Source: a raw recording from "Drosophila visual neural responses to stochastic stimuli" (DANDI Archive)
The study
The authors altered ion channel expression in single cell types of the Drosophila motion-detection circuit and asked how the timing of excitatory and inhibitory inputs relates to the speed tuning of motion detection. T4 (light edges) and T5 (dark edges) are direction-selective cells.

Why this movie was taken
It is one of many recordings comparing manipulated flies with controls, not chosen for what it shows. By its label this female fly is a genetic control: cac (calcium channel cacophony) RNAi transgene with no target cell type. T4 and T5 in the optic lobe of the living fly express GCaMP6f (brighter when calcium rises), imaged by two-photon at 930 nm. Left: fluorescence. Right: change from baseline (dF/F against each pixel's 25th percentile in the clip; black -100%, white +564.5%). The clip runs 0 to 59.69 s, 195 frames, each averaging 4 raw frames (about 0.31 s at the stated 13 Hz; the series header says 3 Hz, taken to be an error), from the first 780 of 12762 raw frames. The session included random gratings, but stimulus content and times here are not stored. Stripes or uniform flicker are probably stray stimulus light. Motion correction can leave black margins and jumps; 72 raw frames were moved back. Bleaching uncorrected; scale not recorded; view may be rotated or mirrored.

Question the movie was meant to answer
When and where does T4/T5 calcium change during the visual stimulation session in a control fly?

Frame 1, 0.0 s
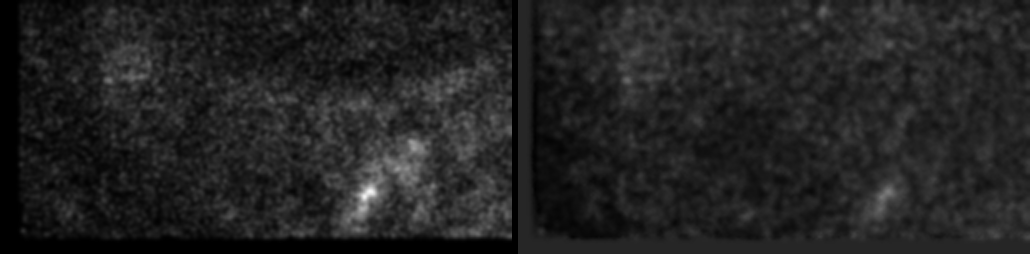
T4 and T5 are the first strongly direction-selective cells in the fly's motion pathway. In other work, T4 dendrites in the medulla's innermost layer and T5 dendrites in the lobula's first layer each collect input from a few neighbouring points of the eye. Fast excitation and differently timed inhibition combine so that motion in one direction depolarizes the cell most. Its axon carries that signal to one of four direction-specific lobula plate layers. Depolarization opens voltage-gated calcium channels, which GCaMP6f reports with a lag of tenths of a second. The study changes channels in single cell types to shift input timing and speed tuning; here the cac RNAi has no target cell type, so the circuit should behave normally.

At the start most of the T4/T5 neuropil is quiet, with dim GCaMP6f near its own baseline. Two groups of neurites are exceptions. A small elongated patch is brightest and about 50% above baseline, so its brightness probably reflects some calcium as well as dense expression. A diffuse group on the far side is much dimmer but raised almost as much. The patches beside the elongated one are fluorescent but little raised, more like resting indicator. I cannot tell dendrites from axon terminals here, nor whether this activity is visually driven or spontaneous.

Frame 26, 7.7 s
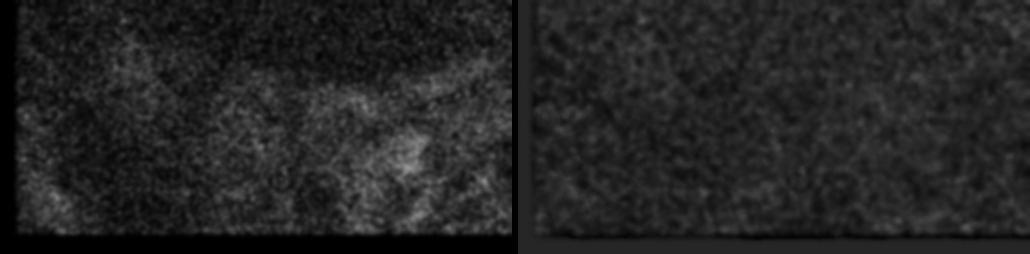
T4/T5 activity is weak and brief in these first seconds. The elongated patch has lost most of its raised dF/F within 0.3 s. GCaMP6f can fall by about half in that time (its decay in hippocampal dendrites implies roughly 0.3 s; PMC5138832), so calcium may simply have cleared, though a small focus shift could help. The adjoining patch then rises slowly to about 40% above baseline at 2.5-2.8 s and is back near rest by about 4 s, so it is not simply resting indicator, as I suggested earlier.

Because T4 and T5 are retinotopic and sorted by direction, successive patches could reflect a stimulus reaching neighbouring points of the eye or a change in its direction. Spontaneous activity or a focus shift could also explain rises this small, especially as the view was realigned at about 5.2 and 6.5 s.

By 7.7 s the neuropil is more broadly visible, including a patch at its far edge, but dF/F is nearly flat. This resembles resting indicator in a slightly different plane more than a population response.

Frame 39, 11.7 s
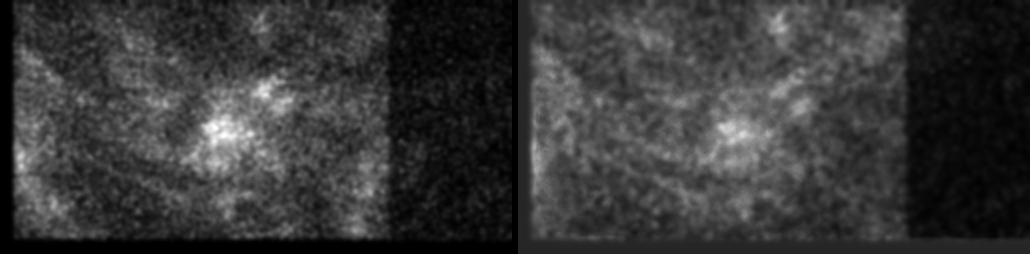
T4/T5 calcium now rises strongly, first in one place and then along the neuropil. A compact border group and its weaker central neighbour begin to brighten by 8.9 s. The border group reaches about twofold above its baseline by 9.8-10.5 s and stays high through 11.7 s. A separate, diffuse far-side group then becomes active, about 110% up at 11.1 s and 180% at 11.4 s. At 11.7 s the central group is strongest, about 260% up, as the far-side group falls. Another bright patch hardly changes in dF/F, so its brightness is mostly resting indicator. The order from far side to centre suggests retinotopic neighbours being depolarized in turn, each opening calcium channels briefly.

From 8.6 s the unlabelled tissue beside the neuropil also brightens, probably because the stimulus screen adds stray light. This lifts dF/F uniformly without calcium, but the local rises far exceed it. Other control flies in the dataset respond at the same times, so visual drive is much more likely than spontaneous activity. The first cells reached by a bright edge, or a change in mean light, could explain the earlier border response.

The signal lost across one side at 11.7 s is a realignment margin; it does not mean those cells went silent.

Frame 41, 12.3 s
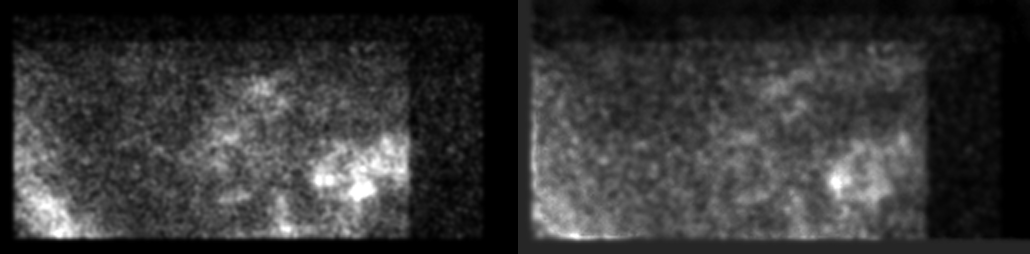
T4/T5 activity moves on from the central group to neurites farther along the neuropil, within 0.6 s. A small focus near the cut-off side appears by 12.0 s. By 12.3 s it is stronger in the same place and joined by a larger cluster, whose strongest part is about 300% above baseline. The central group meanwhile drops from about 260% to 140%, as expected once depolarization has passed and calcium is being cleared. This continues the far side to centre order of the previous second.

The field margins shift, but the basal focus, the far-corner neurites and the rest of the neuropil outline keep their places. The cut-off side is therefore a realignment effect, and brain movement does not explain the new cluster. A small depth change could still add some brightness. The lost strip may hide activity that has already passed beyond the margin.

The far-corner neurites brighten too while staying in place, so a second set of labelled cells may be driven at this moment.

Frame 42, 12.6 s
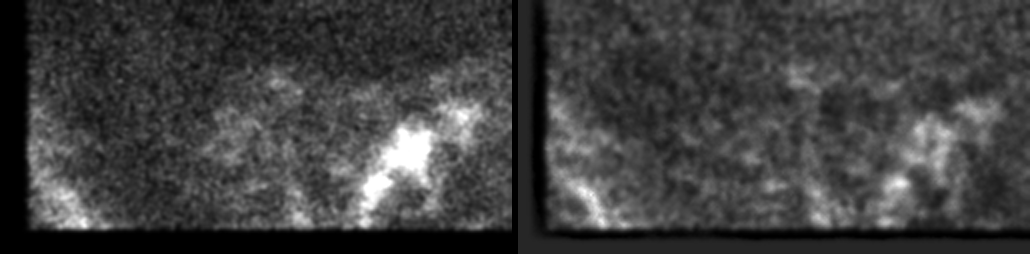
T4/T5 calcium now rises in the oblique band, the next neurites in the path of the activity. The cut-off side has returned, and the band's core is very bright in fluorescence and about 230% above baseline, so it holds much calcium as well as dense GCaMP6f. The outer lobe just beyond it has begun to rise, at about 140%. The cluster active at 12.3 s has weakened, and the central group has fallen further. Activity passed from neighbour to neighbour, with each group clearing behind it, explains this better than neurites returning to focus.

The tissue shifts a little in this step, about as far sideways as a small neurite group is wide at most, and some of the thin bright edges in dF/F follow from that. This includes part of the streak in the opposite corner. That corner was already bright at 12.3 s while in place, so a real response there is likely too.

Movements of the proboscis, gut or legs can displace the brain in tethered flies; the cause of the small shift here is not visible.

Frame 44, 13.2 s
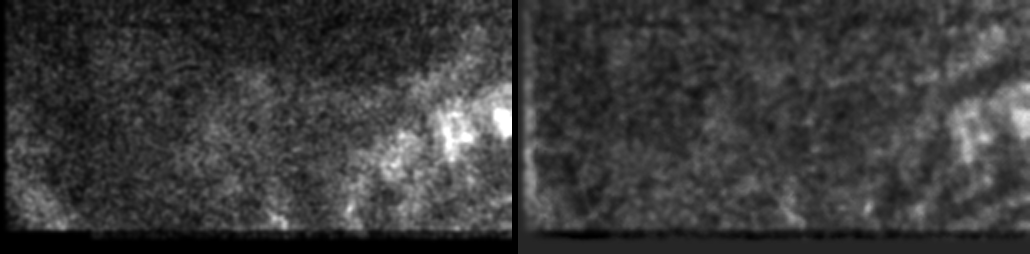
T4/T5 activity travels along the oblique band, one group of neurites after another. The core dims from about 230% to 130% above baseline by 12.9 s but stays in view, while the next lobe outward reaches about 330%. By 13.2 s that lobe has weakened to about 215%, and the strongest signal, about 270%, is in another group at the edge of the field. The tissue shifts slightly the opposite way, so sideways brain movement cannot produce this advance.

This completes one sweep that began on the far side at 11.1-11.4 s and took about two seconds to cross the field. In T4 and T5, neighbouring neurites view neighbouring points of the eye, so a moving edge would depolarize them in turn, each opening calcium channels briefly. Other control flies show an ordered sweep at the same time in their recordings, so a shared stimulus, not a spontaneous wave, is the best explanation. Stray light has increased since about 8.6 s, which suggests a bright edge; T4 responds to brightness increments and T5 to decrements (PMC5582866), so T4 is the likelier source.

The fall by roughly half within about 0.3 s fits GCaMP6f. The streak in the opposite corner loses most of its dF/F, which fits a short response or a displaced border.

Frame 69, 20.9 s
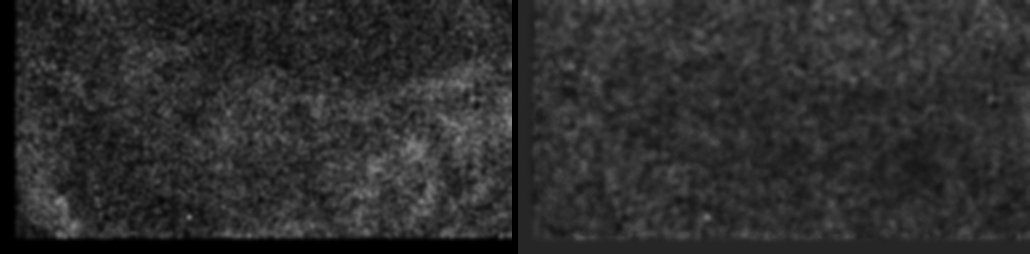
T4/T5 calcium falls back toward rest, and the groups of neurites recover at different rates. The outer lobe of the oblique band drops to about 100% above baseline by 13.5 s but lingers at 65-100% until about 17 s before falling to about 20% at 20.9 s. The group at the field edge stays at roughly 115-140% from 14.5 to 17 s, then declines to about 40% by 20.9 s. The central and border groups are moderately raised at 14.5-16.6 s, then fade.

The unlabelled tissue remains brighter than at the start for most of this time, so part of this shared elevation is probably stray stimulus light. The local excess in the edge group and lobe is larger than that and still suggests calcium. Its persistence for several seconds is slower than GCaMP6f's own decay, so continued or repeated synaptic drive there is likely, though the field border cuts the edge group off.

The band stays visible as dF/F falls, so much of the loss is probably calcium clearance as channels close and pumps extrude the ions. By 20.9 s its resting fluorescence is fainter, from the dimming background and perhaps a small focus change. No travelling response occurs: the cells seem to receive light but little effective motion.

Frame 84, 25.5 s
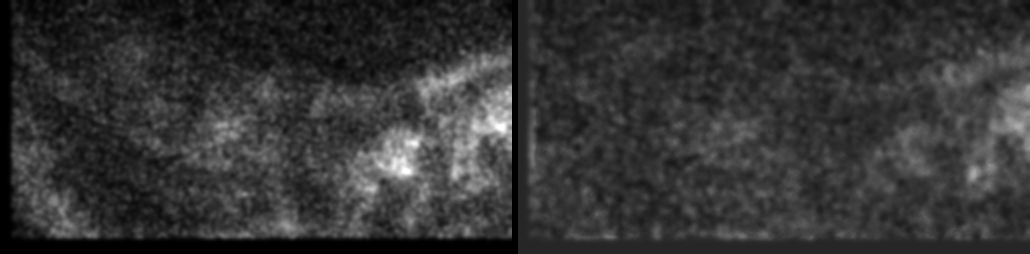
T4/T5 neurites become active again after staying near rest until about 22.5 s, and the activity now crosses the neuropil in order. Calcium rises in the far-side group at 23.4-23.7 s and in the central group at 24.0 s. A broken strip across the neuropil's thickness follows at 24.3-24.6 s, then the oblique band and border at 24.9 s. The edge group peaks at 25.2 s, about 260% above baseline, and is already falling at 25.5 s.

The field margins move little, so activity itself travels. The order is the same as at 11.1-13.2 s, so retinotopic neighbours are again depolarized in turn. Other control flies in the dataset show a sweep at this time as well, which makes visual drive far more likely than a spontaneous wave. Stray light in the unlabelled tissue is now declining, so a dark edge moving the same way as the first is plausible, and T5, which responds to brightness decrements (PMC5582866), is the likelier source. The strip could be several layers serving the same part of the eye, though I cannot identify layers here.

A weak rise in the edge group already at 23.1-23.7 s does not fit a single sweep; leftover local drive or a small focus change, hinted at by fine oblique lines from 23.7 s, could explain it.

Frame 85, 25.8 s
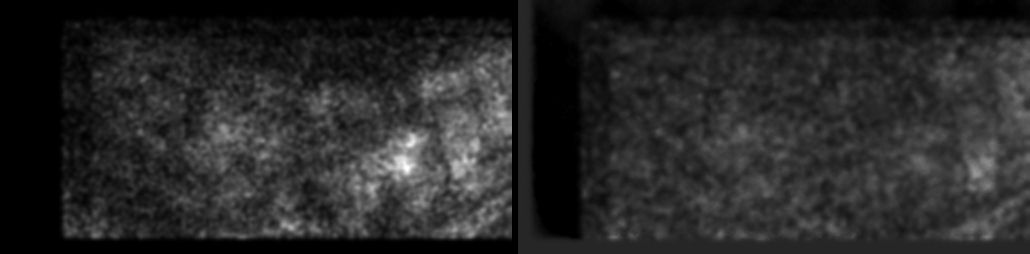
T4/T5 calcium falls in the edge group as the sweep leaves the field. That group drops from about 210% to about 105% above baseline in 0.3 s. GCaMP6f's own decay is about this fast, so brief depolarization followed by clearance is enough to explain it. A small focus beside the edge group stays about 160% up, as if its neurites are still driven or clear calcium more slowly. The oblique band's core keeps its place and is still moderately raised, so its brightness combines remaining calcium with dense resting GCaMP6f.

The wider blank margin comes from realignment and hides the faint neurites at the far side; it does not mean they went silent. The neuropil outline and basal focus are where they were, so brain movement does not account for the edge group's dimming. Blurring of the band's upper arm and stronger fine texture in the nearby corner still leave room for a slight depth change, which could alter the amounts but not the order. This step reads best as the end of the sweep.

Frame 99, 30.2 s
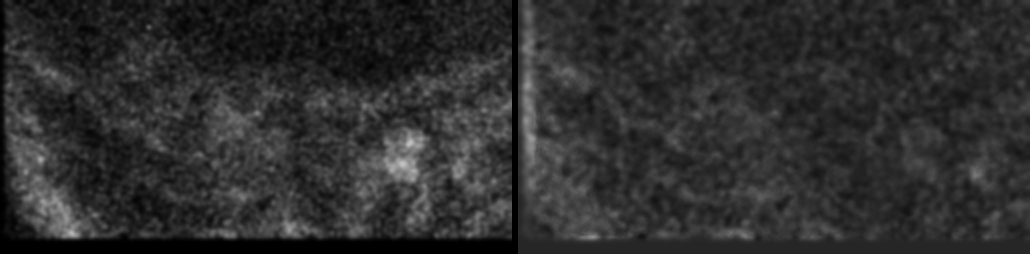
T4/T5 calcium settles toward rest over these four seconds, with neurites at opposite ends of the neuropil active at different times. The edge group goes on falling steadily after the sweep, to about 40% above baseline by 27.4-28.0 s and 25% by 29.5 s. The oblique band's core lingers at about 60-70% until 28.0 s and fades as its fluorescence drops. A small focus beside the edge group declines slowest, from about 105% at 27.4 s.

As the band fades, a far-side group brightens weakly in both fluorescence and dF/F, clearest at 28.3-28.6 s and nearly gone by 29.5 s. A weak synaptic drive to another part of the retinotopic map could explain this. But fine oblique strands sharpen there at the same time, so a small depth change is at least as likely.

The far corner's bright neurites return to view with little dF/F, so they mostly show resting indicator; the raised strip along the margin is a realignment artefact. The unlabelled tissue is now as dim as at the start, so stray light no longer lifts the signal. By 30.2 s only the small focus remains clearly raised, about 65%, consistent with weak residual drive, slow calcium clearance or an unusual plane.

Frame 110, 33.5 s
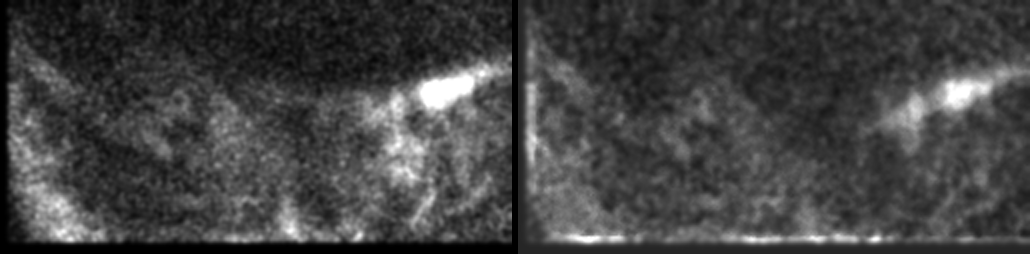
T4/T5 neurites stay near rest for about three seconds, then one compact stretch along the neuropil border becomes intensely bright. A far-side group is weakly raised from about 31.4 to 32.9 s, perhaps from mild synaptic drive or a small focus change. The border stretch jumps from about 25% above baseline at 32.9 s to over 200% at 33.2 s and about 250% at 33.5 s. By then the adjoining neurites toward the interior are rising. Most of the neuropil stays quiet, including much of the densely labelled group below, so the drive is local. Strong preferred-direction input to a few retinotopic neighbours could open their calcium channels this quickly.

The blank margin at 32.6-32.9 s comes from realignment. The border site was in view then, and dim, and the basal focus and neuropil outline shift only slightly, so the site was not simply uncovered. The unlabelled tissue begins to brighten again as the response starts, so stray stimulus light is probably increasing, as it did from 8.6 s. Other control flies also begin to respond at about this time. Visual drive, perhaps another bright edge, is therefore more likely than spontaneous firing. Fine oblique neurites that sharpen nearby may add a small focus effect.

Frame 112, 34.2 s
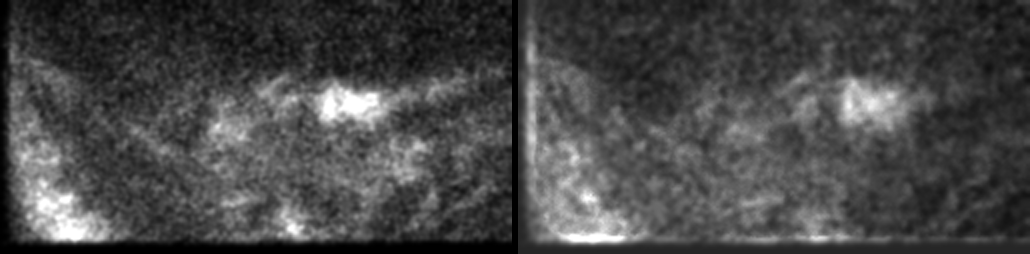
T4/T5 activity passes along the neuropil border, from the first bright stretch to its inward neighbours. The adjoining neurites become strongest in dF/F by 33.8 s, while the first stretch is still about 165% above baseline. By 34.2 s the first stretch has fallen to about 30%, leaving a compact raised group in the second region. The next border group beyond it, flat until now, jumps to about 110% at the same moment, so the front is still advancing. The central group below it also rises.

The densely labelled group and basal focus keep their places, so sideways brain movement cannot explain the transfer, and fading in place favours calcium over tissue merely entering focus. The order runs opposite to the sweeps at 11.1-13.2 and 23.4-25.5 s. Motion in the reverse direction would do this, exciting the same retinotopic map from its other end, probably through other T4/T5 subtypes. Other control flies also reverse their order here.

At 34.2 s the far corner brightens in fluorescence and dF/F while its neurites stay in place, so it may be responding too, although changing fine texture means a depth shift could contribute.

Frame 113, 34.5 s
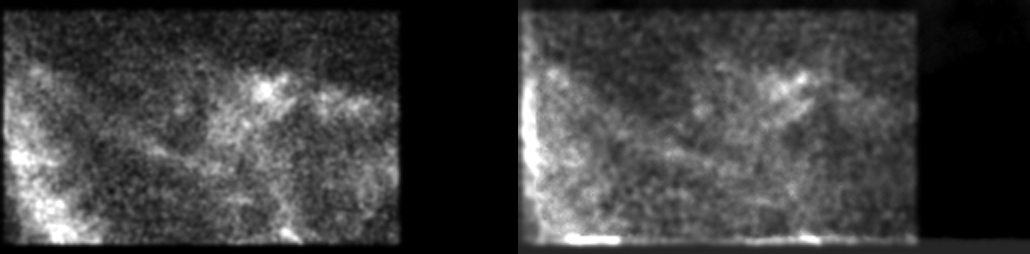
T4/T5 calcium leaves the compact group that was active at 34.2 s and surges in the next border group. That group goes from about 110% to 270% above baseline in 0.3 s and becomes the strongest part of the neuropil interior. It is the same site that was active at 9-11.7 s, now reached from the other side. The compact group behind it loses most of its dF/F while some fluorescence remains, as expected when calcium clears from labelled neurites. The central group below is also rising. Sequential drive to retinotopic neighbours explains this well.

The basal focus, far-corner neurites and neuropil border stay within a small fraction of the field of their earlier positions. The large loss of one side is therefore a realignment effect, not evidence of large brain movement, and it hides any activity there. An oblique process sharpens and the surrounding texture changes, so a slight depth change may alter the size of the response.

The intense dF/F along the opposite margin is a border artefact, and the far corner's own modest elevation remains ambiguous.

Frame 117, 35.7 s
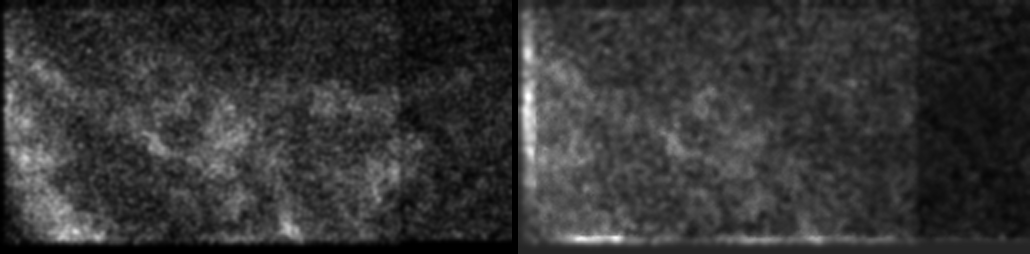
T4/T5 calcium moves on toward the far side, then falls. The central group is strongest at 34.8 s, about 240% above baseline, as the border group drops to about 90%. At 34.8-35.1 s a separate patch along the upper border and then the broader far-side group rise, the latter peaking at about 180% at 35.1 s, with an oblique process near the far corner also bright. All have weakened by 35.7 s, but the central group is still about 105% and the far side about 65% up. Part of this remainder is stray stimulus light, which also lifts the unlabelled tissue.

The sweep has now crossed from one end of the neuropil to the other in about two seconds, in the reverse order to the first two. The basal focus and far corner hold their places, so sideways movement cannot explain the succession. Successive excitation of retinotopic neighbours fits, with each group's calcium then cleared, and the shared timing with other control flies argues against a spontaneous wave. Light is increasing, so T4 is again the likelier source. The process's sharpening still permits a small depth change.

The recovered side shows no strong activity at 35.7 s, but incomplete frame averaging probably understates its signal.

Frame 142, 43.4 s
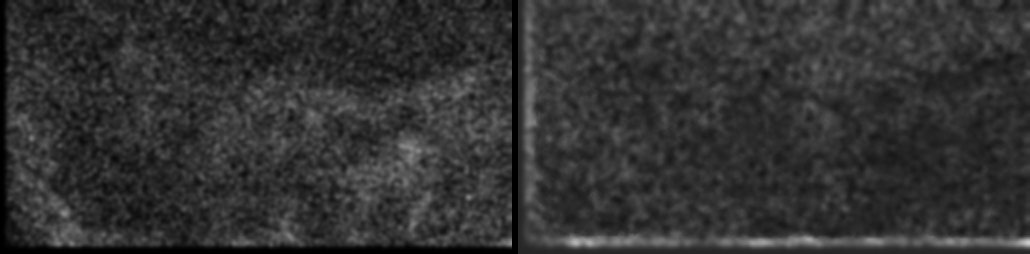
T4/T5 calcium finishes falling and then the cells stay near rest for about five seconds. The central and far-side neurites lose most of their remaining dF/F by 36.9-38.2 s. The recovered side holds a weakly raised curved strip at 36.9 s, which fades over the next few seconds. This could be brief local drive or tissue crossing the focal plane.

From 39.1 to 40.9 s the border group and oblique band stand out again in fluorescence but barely in dF/F. The unlabelled tissue is also at its brightest then, so most of this low, widespread elevation is probably stray stimulus light on top of resting indicator, with at most slight calcium entry in the border group. All dim again by 43.4 s. The basal focus also weakens, hinting at a small depth change.

With field margins steady from about 38.5 s, the lack of strong local rises means the cells receive little effective excitation although the light apparently stays on. T4 and T5 need motion or local contrast change rather than steady light, so a bright but static display would fit. Motion in directions that these cells do not prefer remains possible; stimulus records would be needed to choose.

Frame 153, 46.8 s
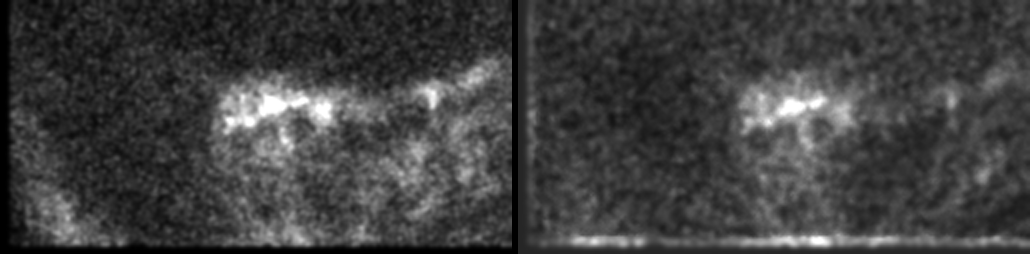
T4/T5 neurites stay near rest until about 44.9 s, then calcium sweeps from one end of the neuropil toward its centre in roughly 1.3 s. Neurites at that end are about 100% above baseline by 45.5 s and 250% at 45.8 s. By 46.2 s the rise has a clear front partway along the border, and by 46.8 s it is strongest in the central border group, which was dim until 46.2 s. Behind the front, the first neurites lose most of their dF/F but stay fluorescent, as expected while calcium clears from labelled cells.

The opposite corner holds its place with little dF/F and the margins barely move, so sideways movement cannot explain the advance. The order matches the sweep at 33.2-35.1 s. It occurs at the same time in other control flies of the dataset, so an edge depolarizing retinotopic neighbours in turn is the best explanation and a spontaneous wave is unlikely. Stray light in the unlabelled tissue is now falling, which suggests a dark edge, and T5, which responds to brightness decrements (PMC5582866), as the likelier source.

The front spans much of the neuropil's thickness, but the border strip responds most. Perhaps that layer's cells prefer this direction; layers cannot be identified here.

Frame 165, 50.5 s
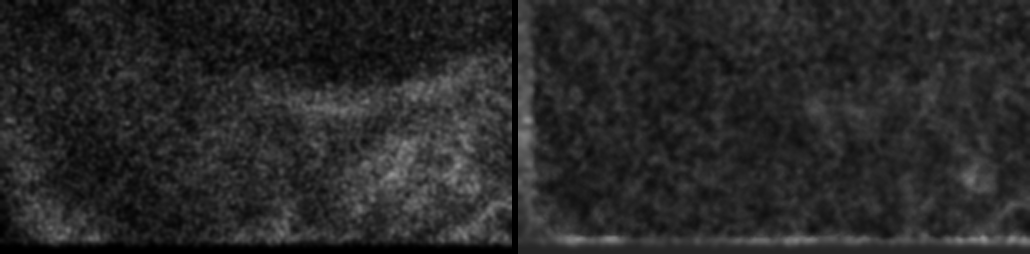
The T4/T5 sweep continues past the centre and then dies out. At 47.1 s a new patch beyond the central border group is clearly raised, while that group has fallen from about 180% to 100% above baseline. At 47.4 s the raised patch lies farther on and the central border group is down to about 45%. Halving every 0.3 s is what GCaMP6f's own decay allows after a short depolarization, so no focus change is needed to explain the fall. Weaker signal remains in the neurites just passed until about 48.5 s, probably as they clear their calcium. The basal focus and the neurites where the sweep began stay in place. Responses at this far end are weaker than at the start, so fewer of the cells there may be driven by this edge.

The unlabelled tissue dims until about 50 s, as if the screen is still darkening. The neuropil then stays near rest apart from a small focus at the end where the sweep began, still about 75% above baseline at 50.5 s. By then even densely labelled neurites dim and a fine process appears in the corner, suggesting a focus change as well as the loss of stray light.

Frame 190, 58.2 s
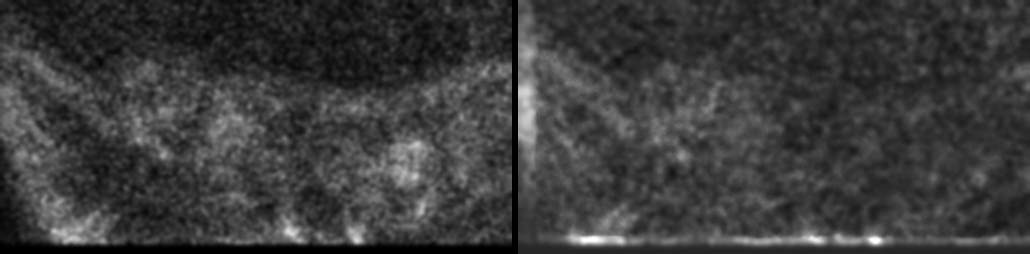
T4/T5 neurites stay close to rest for nearly seven seconds, with no strong local rise or travelling sweep. The densely labelled group that dimmed at 50.5 s regains fluorescence by 52.9 s with little dF/F, which supports a focus change rather than calcium loss. The small raised focus near it persists at about 75% through 56.9 s and is no longer distinct by 58.2 s. That far outlasts GCaMP6f's own decay, so weak sustained drive is possible, but neurites lying in an unusual plane would look the same.

At the opposite end, a thin oblique strand appears by 51.7 s, stays visible and becomes a broader strip. This slow change probably reflects tissue drifting into focus, since neurites usually out of plane have a low baseline. From 57.5 s something different begins: the central group climbs from about 10% to 95% above baseline by 58.2 s and the far-side group to about 80%. The unlabelled tissue also starts to brighten, as it did before the responses at 8.9 and 33.2 s. A visual response is therefore probably starting, with stray light accounting for part of the diffuse lift.

The quiet interval itself coincides with the dimmest background, so the display was probably dark or still and gave T4 and T5 little to respond to.

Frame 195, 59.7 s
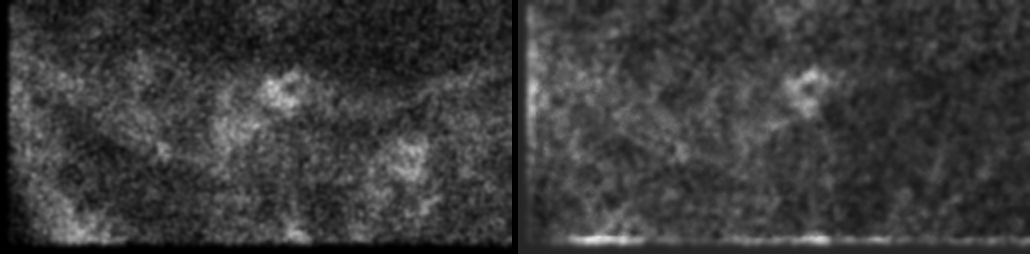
T4/T5 calcium rises again as the clip ends. The central group reaches about 150% above baseline at 58.5-58.8 s. The neighbouring group at the neuropil border begins to rise at 58.5 s and brightens in place, becoming the strongest interior signal at 59.7 s, about 145% up, while the central group falls to about 100%. This border group is the same site, with the same neighbour, that was active at 9-11.7 s.

The unlabelled tissue is brightening too, as it did then, so stray stimulus light is probably rising again, about 24 s after the last increase. The return of the same response with the light, and activity at the same time in most other control flies, favour visual drive. An edge depolarizing one set of retinotopic neighbours after another could do this, though only a short part of the response is in the clip.

The active site has a dark centre, and a notched outline was present there at 9-10.5 s. Perhaps these are neurites around an unlabelled profile, or a cell body whose nucleus excludes GCaMP6f. The basal focus and densely labelled group stay in place, arguing against sideways movement, but the oblique strand fades, so a depth shift may contribute a little. The clip ends before any decay.

